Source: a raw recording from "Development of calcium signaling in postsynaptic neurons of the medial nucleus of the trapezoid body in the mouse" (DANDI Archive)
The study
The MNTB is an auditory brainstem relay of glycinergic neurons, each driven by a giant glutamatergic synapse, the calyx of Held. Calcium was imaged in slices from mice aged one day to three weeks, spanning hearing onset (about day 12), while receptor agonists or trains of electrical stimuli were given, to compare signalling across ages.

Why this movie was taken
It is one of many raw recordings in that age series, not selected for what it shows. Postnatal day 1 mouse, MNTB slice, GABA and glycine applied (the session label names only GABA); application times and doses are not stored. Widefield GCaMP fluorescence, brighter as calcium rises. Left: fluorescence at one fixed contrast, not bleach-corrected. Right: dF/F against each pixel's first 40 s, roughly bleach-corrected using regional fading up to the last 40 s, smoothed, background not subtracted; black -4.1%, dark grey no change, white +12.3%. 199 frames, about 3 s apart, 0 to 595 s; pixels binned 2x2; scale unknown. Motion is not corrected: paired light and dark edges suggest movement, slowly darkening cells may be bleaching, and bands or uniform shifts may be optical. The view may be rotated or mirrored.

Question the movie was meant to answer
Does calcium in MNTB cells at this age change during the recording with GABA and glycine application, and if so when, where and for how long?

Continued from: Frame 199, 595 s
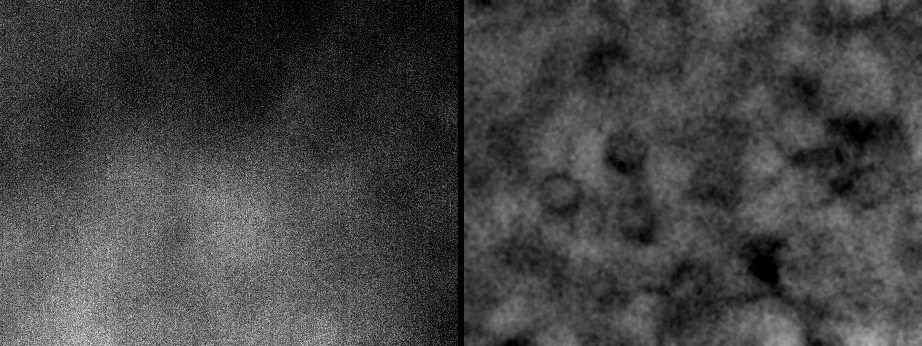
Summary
MNTB neurons turn glutamatergic input into glycinergic inhibition. In many newborn neurons, high internal chloride lets GABA depolarise the cell and open voltage-gated calcium channels (PMC4085902); the same receptors can instead shunt excitation. Here no group of somata brightened abruptly together between 0 and 595 s.

Somata and neuropil did share one diffuse change. The field brightened slowly from the first frame, more quickly from about 144 to 156 s, peaked about 3.3% above baseline near 240 s, and faded after about 258 s.

The tissue also drifted through focus. Fine detail declined from about 50 s to the end, with nearly half the loss by 150 s. The main dark dF/F shapes lie where cells were in focus early on: the thin ring over the ring-shaped soma, the dark soma over the compact bright cell, and the crescent, which filled into a disc between about 300 and 350 s, over the round soma at the tissue edge. They are best read as imprints of cells that left focus, with bleaching possibly adding.

One marginal soma rose from about 30 to 50 s, peaked near 190 s at nearly 7% above the field, and sank to about 2% by the end. Dark bands in single frames at 9, 48, 57, 150, 415, 448 and 580 s, and repeatedly from 264 to 394 s, were probably illumination or camera faults.

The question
The movie answers only partly. It shows no abrupt calcium rise filling cell bodies; the frames at 153, 270 and 595 s show this best. Another day-1 recording with GABA and glycine does contain a soma that brightens abruptly by several percent at about 138 s, and nothing comparable happens here in unmasked tissue.

The best-timed candidate for an agonist effect is the diffuse brightening that quickens at about 144 to 156 s. Three other day-1 recordings, one from the same animal, brighten faster from about 150 s, which points to a shared step in the protocol. Whether it reports calcium, and in which cells, cannot be told: it is similar in bright and dim tissue and outlines no cell. The marginal soma began rising long before this step, so focal drift is its likelier cause. Masked frames such as 415 s cannot be judged at the edges. Without application times or proof that these cells can respond, the movie cannot show that the receptors were silent or exclude weak, slow or brief calcium changes.

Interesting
1. The brightening that quickens near 150 s and subsides after about 258 s may be a weak calcium rise in neuropil, glia or defocused neurons during agonist application. I am fairly confident that it is real and linked to the protocol, but have low confidence that it is calcium, because solution exchange, tissue swelling, light drift and defocus could produce it. A vehicle-only exchange, a calcium-insensitive reference fluorophore, timed agonist and receptor blockers would test this.

2. Chloride extrusion matures early in the brainstem, where GABA turns hyperpolarising at about P2 to P4 in one respiratory nucleus (PMC4585146). The depolarising drive in these MNTB cells may therefore already be too weak to open calcium channels. Confidence is low, because nothing here reports chloride or voltage. Gramicidin perforated-patch recording, which preserves internal chloride, would test it.

3. A soma at the side of the field also brightened slowly, by about 1.4% over the field near 240 s, and faded by about 440 s. Its time course partly resembles the diffuse change, so a local response is possible, but its outline sharpened and blurred in step, which favours focus. Focus-locked confocal imaging would separate these.

4. No soma shows a convincing spontaneous transient. The neurons may be quiet in this slice, or chloride conductance may be shunting them. I am fairly confident that large, prolonged somatic transients were absent from cells in focus and unmasked, but not about the cause; 3 s sampling and haze could hide brief ones. Faster imaging before agonist and a final high-potassium challenge would test activity and sensor responsiveness.

